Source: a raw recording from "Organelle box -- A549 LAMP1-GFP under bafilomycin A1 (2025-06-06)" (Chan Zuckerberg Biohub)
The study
Live A549 human lung adenocarcinoma cells, endogenously GFP-tagged at LAMP1 (a lysosome marker), were given bafilomycin A1 (5 or 50 nM), which blocks lysosomal acidification, or the vehicle DMSO. Imaging began about 3 h or 20 h after treatment, with nine fields per condition.

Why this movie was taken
It is one field of the 5 nM, 20 h condition (well 02, uninfected), part of a collection comparing dose and treatment time; nobody chose it for what it shows. Top left: LAMP1-GFP. Top right: brightfield, one plane. Bottom left: nuclear stain. Bottom right: merge, GFP green and nuclei magenta. Spinning-disk confocal, 0.349 µm per pixel. There are only 4 frames, at 20, 21.65, 22.65 and 23.65 h after treatment, so cells can move, divide or detach unseen between them. GFP is a maximum projection that may not span the cells' whole depth. Fluorescence is reduced in size, with fixed contrast and gamma 0.7; the brightest parts can saturate. Bleaching, drift and focus are uncorrected. The drug was added before filming, so there is no pre-treatment frame.

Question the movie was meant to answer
What are the amount, size and distribution of the LAMP1-GFP signal in cells given 5 nM bafilomycin A1, and do they or the cells change between 20 and 23.65 h?

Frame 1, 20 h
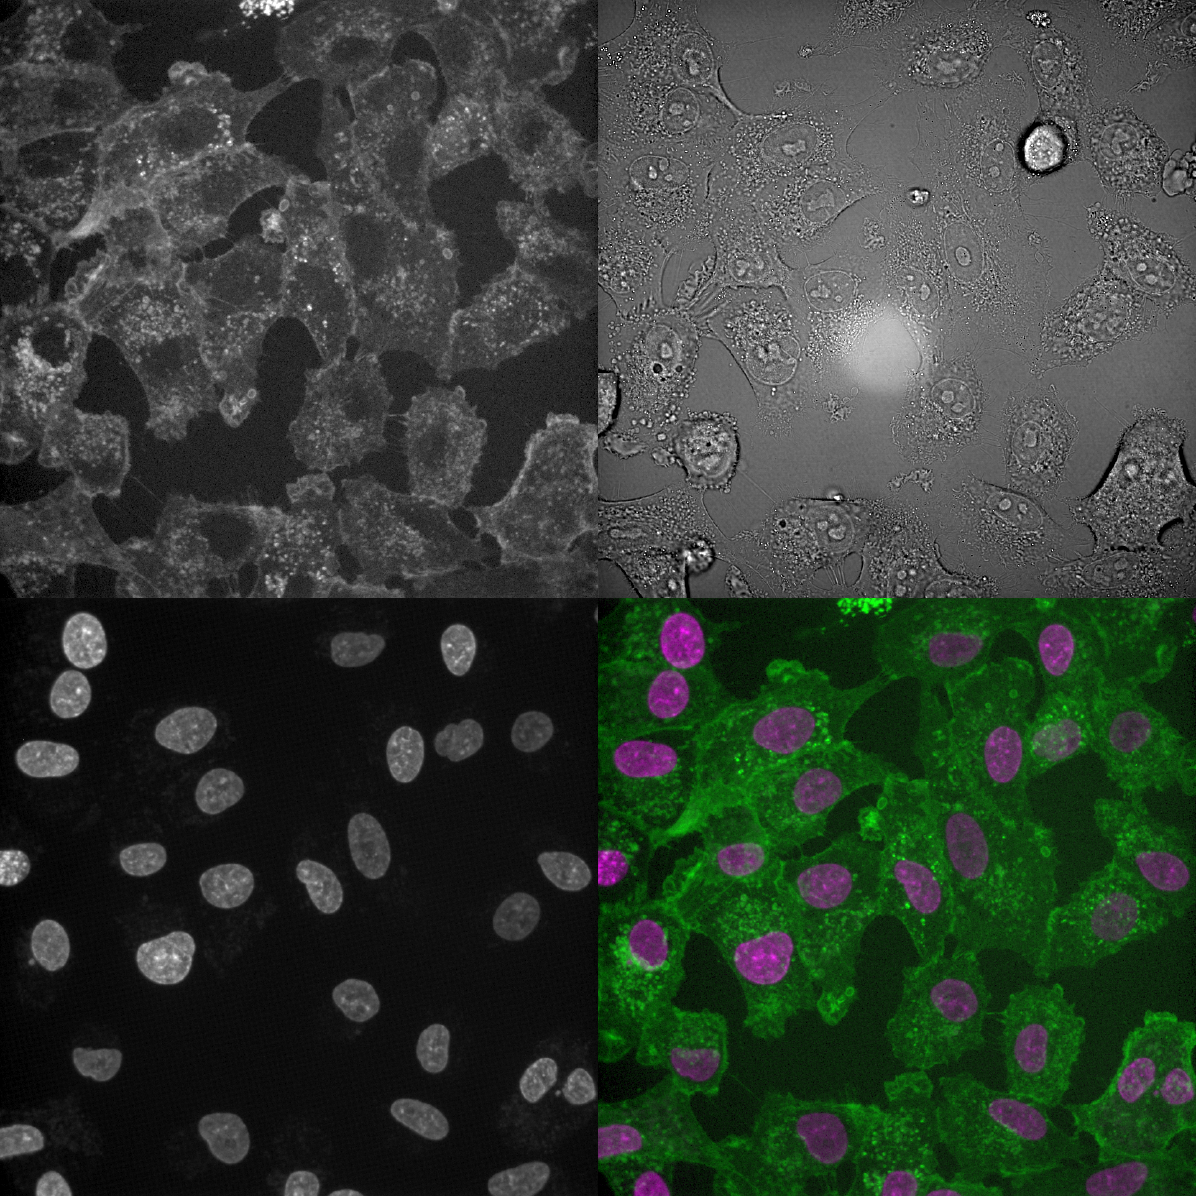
These A549 cells carry GFP on their own LAMP1, a heavily glycosylated protein of the late endosome and lysosome membrane. Normally the V-ATPase pumps protons into these organelles, activating the hydrolases that digest endocytosed and autophagic cargo. Much new LAMP1 travels from the Golgi to the cell surface before it is endocytosed and sorted to lysosomes (PMC13193097). Bafilomycin A1 blocks the pump; in neuroblastoma cells 10 nM, but not 1 nM, raised total LAMP1 (PMC3973706), so 5 nM lies between a silent and an effective dose there.

At 20 h the cells are largely alive and spread, with mostly smooth interphase nuclei and only the odd cell rounded up. LAMP1 is not gathered into compact bright lysosomes: it sits in many faint to moderate puncta, a strong haze, and sharp outlines along edges and ruffles. The vehicle fields instead show tight, bright perinuclear puncta over a weaker haze. Beside the nucleus, the brightest spots are about 3.6 times the median signal here, against 6 to 8 times in vehicle. Another 5 nM field and a 50 nM field at 20 h share the diffuse pattern; a 5 nM field at 3 h still looks like vehicle. This fits a slow drug effect, perhaps LAMP1 failing to reach or stay in lysosomes, though with one vehicle field per time point well differences remain possible. LAMP1 does not report pH.

Cells vary: one at the left and one cut by the upper border remain packed with bright vesicles. A few ring profiles, the clearest about 3 µm across, could be swollen endolysosomes or, near ruffles, macropinosomes; vehicle cells also show some.

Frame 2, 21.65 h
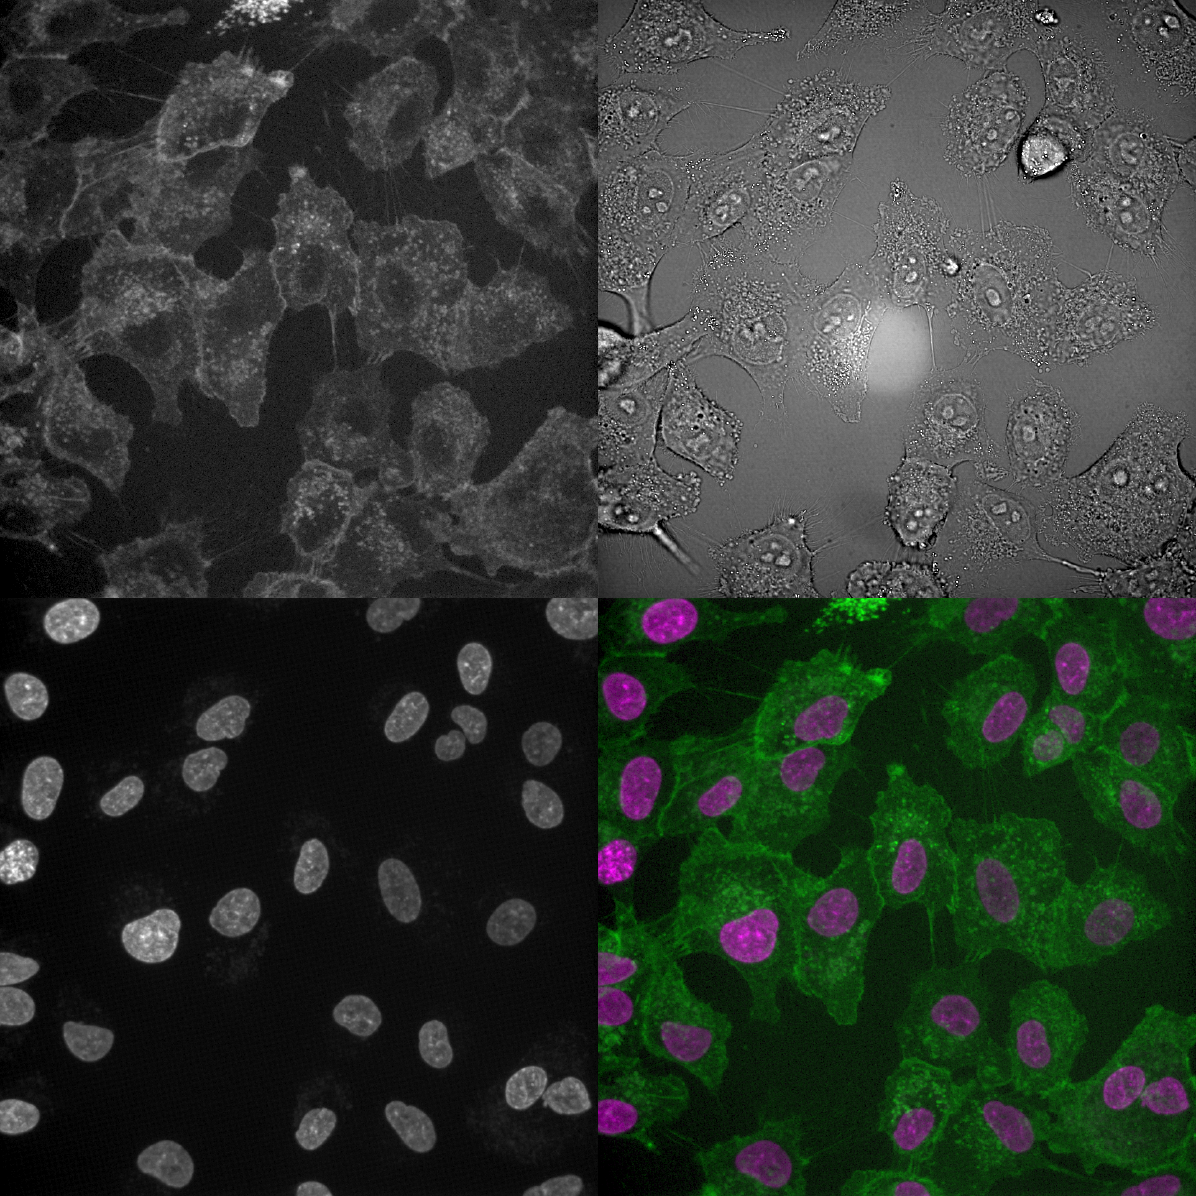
The cells crawl vigorously while their LAMP1 signal dims. Trackable nuclei have moved about 9 µm on average, in different directions, so this is migration rather than a shift of the field. Gaps have opened, spanned by thin LAMP1-outlined threads, probably retraction fibres left as edges pull back. The large binucleate cell at lower right has flattened and its nuclei have broadened; a tiny stained body beside them may be a micronucleus.

LAMP1 puncta are dimmer and stand out less, and the clear ring profiles are no longer evident, although edges and ruffles stay outlined. Vehicle cells, and even the cell-free background, dim over the same interval, so most of this fading probably comes from bleaching or imaging rather than from bafilomycin emptying lysosomes. The cell with the bright cluster at the left cannot be followed confidently. Vesicles do not generally enlarge.

The rounded cell at upper right has stayed round, and what looked like one lobed nucleus now resolves into two small nuclei. One lies in the rounded body and the other in flatter cytoplasm beside it, which the lobed profile at 20 h also overlapped. They may therefore belong to two cells, one rounded and partly overlapping a flat neighbour. At roughly 95 and 125 µm², against about 200 µm² for most nuclei, they would suit recent daughters, but neither frame shows condensed chromosomes, so division is unproven.

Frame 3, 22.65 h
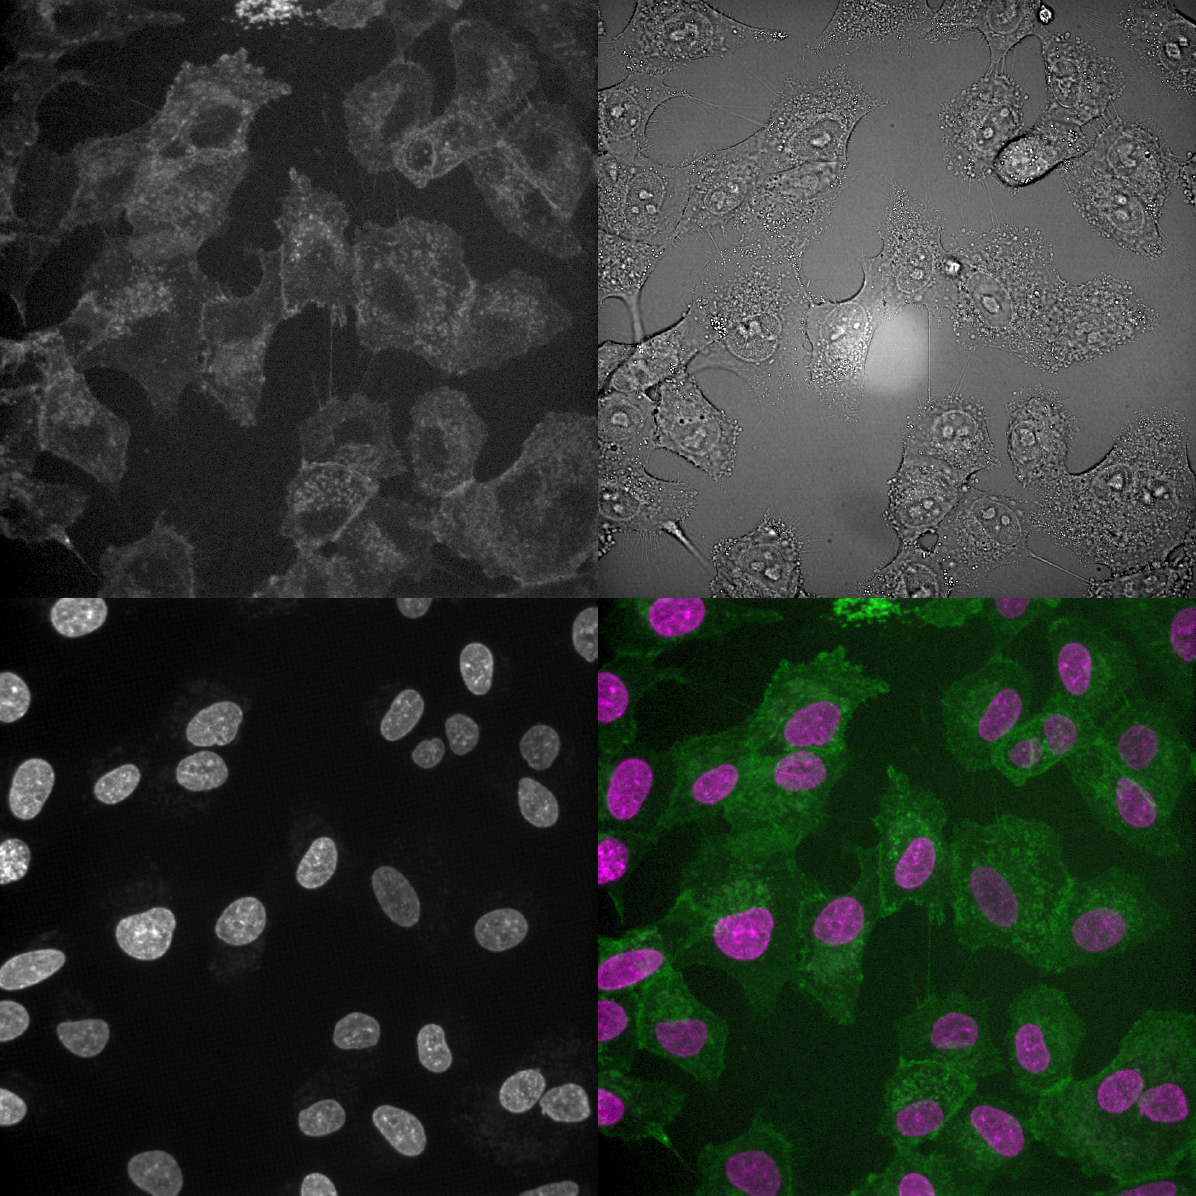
The clearest change is that the rounded cell at upper right is re-attaching. It has flattened into an elongated body with the adjoining flat cytoplasm, and the two small nuclei have drawn apart from about 11 to 13 µm, each smooth-edged with ordinary interphase texture. That argues against nuclear fragmentation. A thin LAMP1 line crosses beside the smaller nucleus and runs on to the cell margin. It is probably the edge where one cell abuts or overlaps the other, which favours two cells, such as daughters entering G1, over one binucleate cell. The LAMP1 ring around that nucleus is this line plus surrounding cytoplasm, not one giant vesicle. No mitosis was seen. A second thick, rounded cell at the left border has flattened in the same interval, so re-spreading is not confined to this pair.

Elsewhere migration has slowed: nuclei have moved only about 2.5 µm in this hour. The cell at upper left has replaced its bright marginal ruffle with a broader, spiky margin, while the central cell still trails retraction fibres.

LAMP1 puncta persist, clustered beside some nuclei and scattered in others, without obvious swelling. The haze and edges dim again, as they do in vehicle cells. The diffuse, edge-rich distribution is therefore broadly stable while the amount of LAMP1 cannot be read from brightness.

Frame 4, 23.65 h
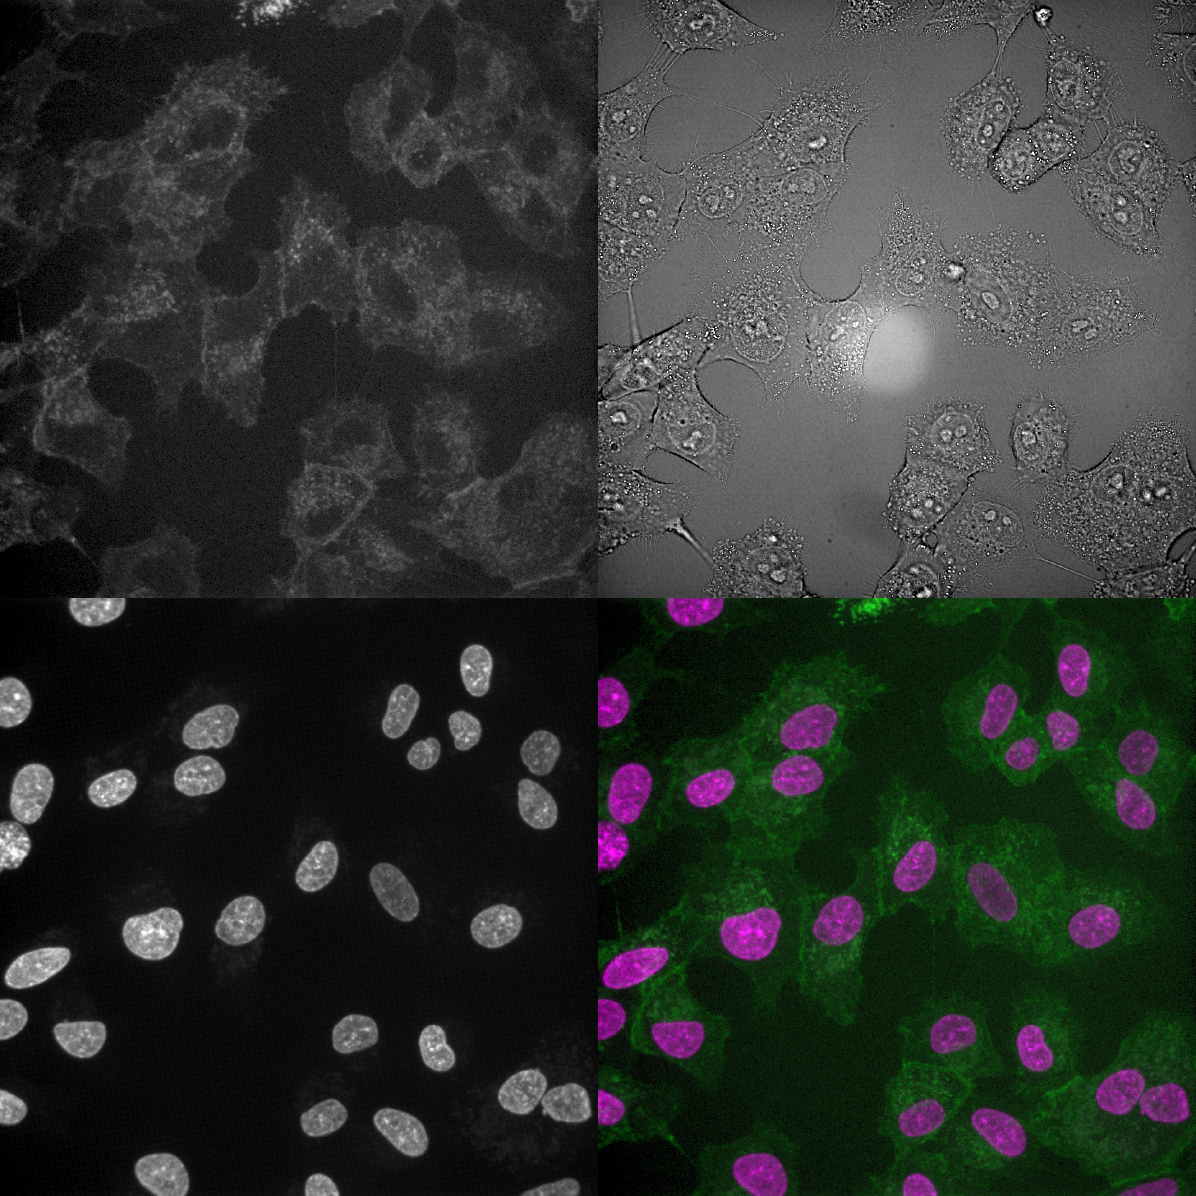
The small paired nuclei at upper right now look more like two daughter cells settling after division. Their centres are about 17 µm apart, up from 13 µm, and brightfield shows a waist between two nucleus-containing lobes, with LAMP1 outlining the lower one. Both nuclei remain interphase-like, with slight folds, and still about half to two-thirds the area of most others. This favours two recently divided cells over one binucleate cell, but neither mitosis nor the final cut was seen.

Elsewhere the cells stay spread and nuclei shift only about 1.4 µm, with no new rounding or nuclear condensation, so no wave of death follows by 23.65 h. The central cell's trailing fibre is thinner and fainter, perhaps because it is detaching or simply dimmed.

LAMP1 organelles remain small puncta, still clustered beside the nucleus in the left-centre and central cells, without clear swelling. LAMP1 haze and edges dim again while the nuclear stain brightens by about a fifth and stays sharp, probably because live cells keep taking up dye. A general loss of light or focus would not raise the nuclear signal, so bleaching of GFP is the simplest reading; LAMP1 turnover could still contribute. Vehicle cells fade at least as strongly, so the dimming is not evidence of a bafilomycin response. What persists from 20 h is the drug-treated pattern itself: weak puncta with haze and edges rather than compact bright lysosomes.

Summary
LAMP1 marks the membranes of late endosomes and lysosomes, which the V-ATPase normally acidifies for digestion. Bafilomycin blocks that pump, but LAMP1-GFP reports where the protein is, not pH. At 20 h these A549 cells are mostly spread and interphase, and LAMP1 sits in many faint to moderate puncta, a strong haze, and along edges and ruffles. Vehicle cells instead hold compact, bright perinuclear puncta with less haze. The diffuse pattern recurs in another 5 nM field and at 50 nM after 20 h, but not in the 5 nM field at 3 h.

Nuclei move about 9 µm by 21.65 h, opening gaps crossed by probable retraction fibres, then about 2.5 and 1.4 µm over the next two hours. The large binucleate cell flattens. A rounded cell overlaps flat cytoplasm at 20 h; two small nuclei resolve at 21.65 h, the round part flattens by 22.65 h, and a waist separates two lobes at 23.65 h. This fits recent division, but no mitosis was captured. LAMP1 signal fades from frame to frame while its perinuclear bias persists in several cells. No wave of rounding or nuclear condensation appears.

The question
Largely answered for distribution, not for amount. LAMP1 forms small puncta, perinuclear to scattered, with few clear ring-like vesicles (about 3 µm across, also found in vehicle), and conspicuous haze and edge signal. Beside the nucleus, the brightest spots reach about 3.6 times the median signal, against 6 to 8 times in vehicle at 20 and 3 h. This fits a slow loss of LAMP1 concentration in lysosomes at 5 nM, but with one vehicle field per time point well effects are not excluded. Between 20 and 23.65 h the pattern persists without general swelling. Signal dims in vehicle at least as much, so the fading is probably mostly bleaching and is not evidence of drug-driven loss; true change in amount stays unresolved. The cells do change: they move, more slowly with time, remodel edges, and one probable daughter pair re-spreads. Slowing also occurs in the 3 h vehicle field, so it need not be the drug.

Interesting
1. LAMP1-GFP haze, edges, ruffles and threads are prominent relative to puncta in the 20 h bafilomycin fields. LAMP1 may recycle to the surface instead of reaching lysosomes, as happens when Arl8b is depleted (PMC13193097), or come from lysosome exocytosis. The shift in pattern is clear; surface exposure and cause are guesses. Test with anti-LAMP1 luminal antibody on unpermeabilised cells, across dose, time and replicate wells.

2. A cell cut by the upper border stays packed with bright LAMP1 vesicles that coincide with its brightfield granules, while its neighbours are diffuse. Its signal falls by about 40%, like theirs. Similar bright cells occur in the other 20 h bafilomycin fields, so some cells may escape the redistribution or store more undigested cargo. Autofluorescence is not excluded. Test with untagged cells, a lysosomal pH probe and a cargo-degradation assay in the same cells.

3. The large binucleate cell keeps a tiny stained body beside its nuclei in all four frames, possibly a micronucleus from a faulty division. This is one cell and such nuclei occur without drug, so a link to bafilomycin is speculative. Test by counting binucleate and micronucleated cells in vehicle and treated wells.

